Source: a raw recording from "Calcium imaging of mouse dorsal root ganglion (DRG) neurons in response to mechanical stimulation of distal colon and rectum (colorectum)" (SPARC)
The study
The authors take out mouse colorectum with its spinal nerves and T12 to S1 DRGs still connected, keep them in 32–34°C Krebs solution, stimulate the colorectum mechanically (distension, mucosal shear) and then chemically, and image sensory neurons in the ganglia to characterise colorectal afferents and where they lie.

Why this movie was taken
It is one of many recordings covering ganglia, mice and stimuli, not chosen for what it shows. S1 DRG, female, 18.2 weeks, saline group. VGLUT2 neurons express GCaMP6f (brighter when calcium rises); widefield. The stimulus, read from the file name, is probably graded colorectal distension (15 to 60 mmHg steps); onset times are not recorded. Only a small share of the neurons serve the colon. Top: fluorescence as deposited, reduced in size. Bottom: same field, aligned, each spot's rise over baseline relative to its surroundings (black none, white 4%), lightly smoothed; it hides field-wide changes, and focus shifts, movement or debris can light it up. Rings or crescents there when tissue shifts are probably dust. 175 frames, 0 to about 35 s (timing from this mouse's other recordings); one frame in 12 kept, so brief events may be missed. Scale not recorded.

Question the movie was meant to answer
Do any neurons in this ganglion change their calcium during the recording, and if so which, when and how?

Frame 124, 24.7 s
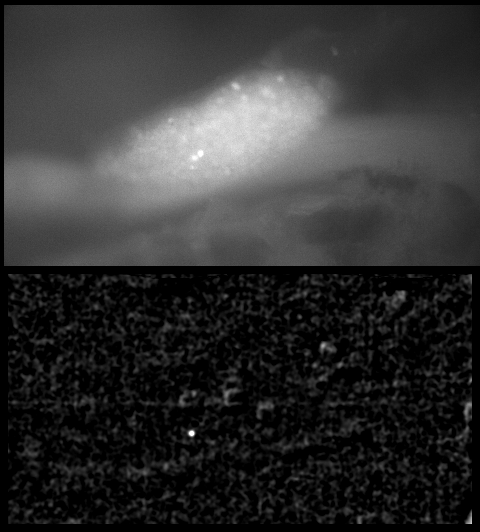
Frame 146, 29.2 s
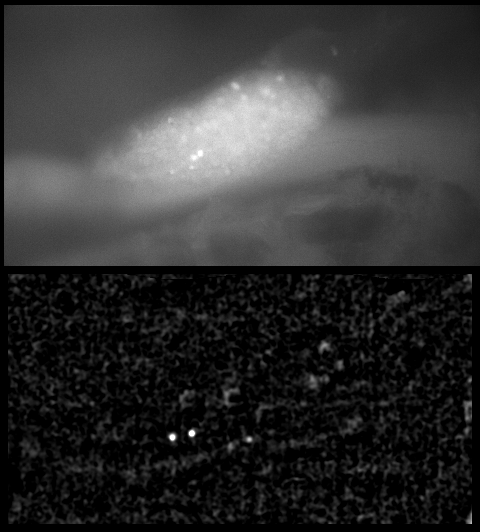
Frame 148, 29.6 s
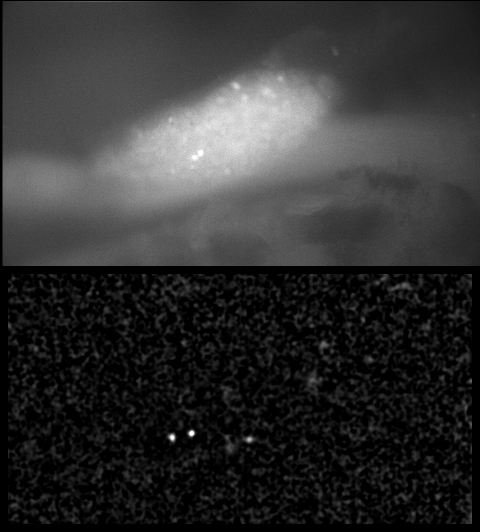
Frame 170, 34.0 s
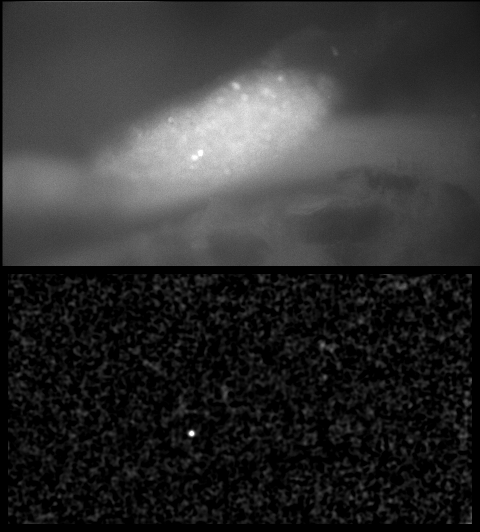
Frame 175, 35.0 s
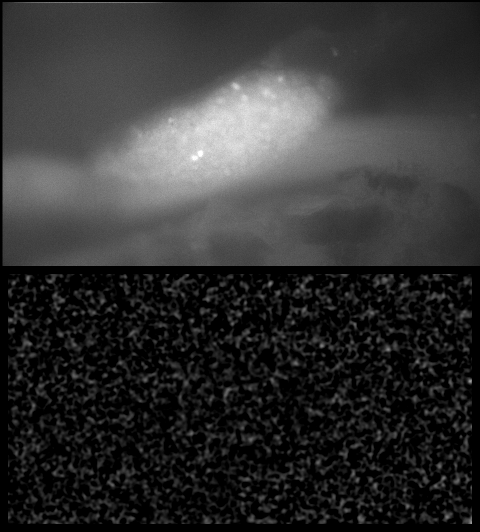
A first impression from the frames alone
Bursting with deep pauses outlasts the final displacement by about five seconds. Seen: after the ganglion returns near 29.3 s the signal drops by 30.4 s, recovers by 31.0 s, is only a trace near 32 s, is bright again at 33 to 34 s and is lost by 35 s. It also bursts at 23.9 to 24.3 s, in the gap between displacements. The tissue is nearly still, so movement explains this poorly. Inference: after-discharge from receptive endings, slow muscle contraction re-stretching the wall, or intrinsic bursting. The spacing of about two seconds is suggestive, but there are too few cycles to call it a rhythm.

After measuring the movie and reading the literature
A few single spikes follow gut stretching
One gut-stretch-sensitive nerve cell gave three brief calcium blips, each about the size of one or two nerve impulses, in the six seconds after the last stretch; it also fires such blips now and then when nothing is being done to the gut, so this is not clearly a burst or a special after-effect.

First, what is missing: no pressure, contraction or nerve-cut test exists here, and only one frame in 12 was kept, so the cause and exact spike number are untested.

The activity itself is real. A small neuron just below the bright central pair gives three discrete calcium transients after the last colorectal step, at 30.8, 32.8 and 33.6 s, and one at 23.9 s in the gap before that step. Each rises 3.5-5.5% between frames against noise of 0.3% and fades over about a second. The tissue around it stays flat and the change is one soma-sized spot. Random spots give 0.04 false events in that window. It is not the only active cell: a noisier third neuron has one event at 33.4 s.

The deposited stack had already been aligned, and its black border records ganglion movement: four steps of about 5 s, the last ending at 29.2 s, as in the published 15-60 mmHg protocol. The border does not move with the three events. Keeping one frame in 12 could hide or merge spikes, not create these.

'Bursting with deep pauses' is the wrong description. In this preparation one spike gives a transient above 3.5% lasting about 1.3 s, and electrode recording confirmed usually more than 3% with recovery in 1-2 s. By inference the events are one or two spikes each and the pauses are indicator decay. Two intervals, 2.0 and 0.8 s, make no rhythm.

Is it an after-discharge? In the second distension trial two transients follow release. Together that is 5 in 10.6 s, against 0 in 15.9 s of earlier rest in those movies (p = 0.010), or 1 in 18.6 s if the gap before the last step is counted (p = 0.026). But the cell also fires at rest in the shear movies, 4 events in 25.9 s, against which the excess is not significant (p = 0.087); against all rest it is 5 in 44.5 s (p = 0.028). These tests assume independent events, which these are not, and windows were chosen afterwards. The reader's own refuter is thus half met: similar transients occur without stimulation, though less often.

The best account is sparse, irregular firing of one distension-sensitive neuron, possibly raised for some seconds after strong stretch. Contraction could drive it, since muscular afferents respond to contraction, but that was not tested; stretch alone sustains discharge in mouse colon endings with nifedipine present, and spontaneous irregular activity is known in human rectal nerves. The nearest paper, PMC7991386, describes single-spike transients but, in what I read, not firing after the steps. One cell and two trials make this an ordinary case.

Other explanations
(a) Ongoing, clustered spontaneous discharge unrelated to the step, about 35%, overlaps the best explanation. For: rest events at 4.0 s (only 0.3-0.4 s before the border moves, so it could be an early shear response) and 0.8 s before shear, and 28.8 s after it; 26.8 s comes only 0.3-0.4 s after shear ends; p = 0.087 against shear-movie rest. Against: 0 in 10.2 s before distension, 2 movies.
(b) Slow contraction or residual wall tension re-stretching the endings, about 30% as the cause behind the best explanation or (a); untested. For: muscular afferents respond to contraction (PMC6288476); the ganglion does not return fully (border 2.4/1.3 px), though drift would do the same. Against: no ganglion movement coincides with the events.
(c) Intrinsic bursting or rhythm, about 5%. Against: unit-size events; intervals 2.0, 0.8 and 2.2 s.
(d) Movement, focus, debris or dust, under 2%. Against: flat annulus, fixed soma-sized spot, sharp rise and slow decay, quiet neighbours, recurrence in 4 of 4 movies of this ganglion, false rate 0.042 per window.
(e) Doublets rather than single spikes: the two-frame rises at 32.8 and 33.6 s could be pairs; 0.2-s sampling cannot tell.

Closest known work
Nearest: PMC7991386 (opened): same group, preparation and protocol, single-spike transients; firing after the steps not described in what I read. PMC6513768 (opened in part): same group; S1 afferents, few spikes per seconds-long stimulus, decay in 1-2 s; no statement on after-firing in the passages read. PMC6288476 (passages): review; muscular pelvic afferents also respond to contraction, muscular-mucosal afferents to stretch and stroking. PMC5298880 (passages): spontaneous irregular multiunit firing in 24 of 28 human rectal nerves, with silences up to 30 s; no distension steps. PMC3791392 (passages): ongoing calcium discharge in mouse colon afferent endings during maintained stretch with nifedipine present; stretch not released. PMC5739434 (passages): rat bladder afferents and spontaneous transient contractions. Left as new: only the timing of five events after release in one S1 neuron.

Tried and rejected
Residual registration shifts (up to about 0.5 px) carry no stimulus timing; the border was used instead. Is Lyr2_2 the same trial on the second camera? Frame-difference correlation is 0.17 or less in size at every lag within 2 s, so treated as a separate trial. Repeated frames: none, minimum mean difference 2.5 grey levels. Shift as driver after release: rejected. False positives: negative-going events 1 against 53 positive in four N1 traces; random ROIs 0.042 or fewer per post window.
Could the excerpting have made it? Keeping 1 frame in 12 can hide spikes or merge doublets but cannot create a +5% soma-sized jump with a decay over several frames. Resizing and the authors' alignment do not explain it, because the annulus is flat and neighbours do not follow. The processed panel was not used for the numbers; its temporal smoothing and clipping at 4% exaggerate the on/off look that suggested bursts.
First T13 analysis used the wrong panel layout and was redone. L6 border too unclear to assign events to steps. Failed scripts (checks in part, 20) are not evidence.

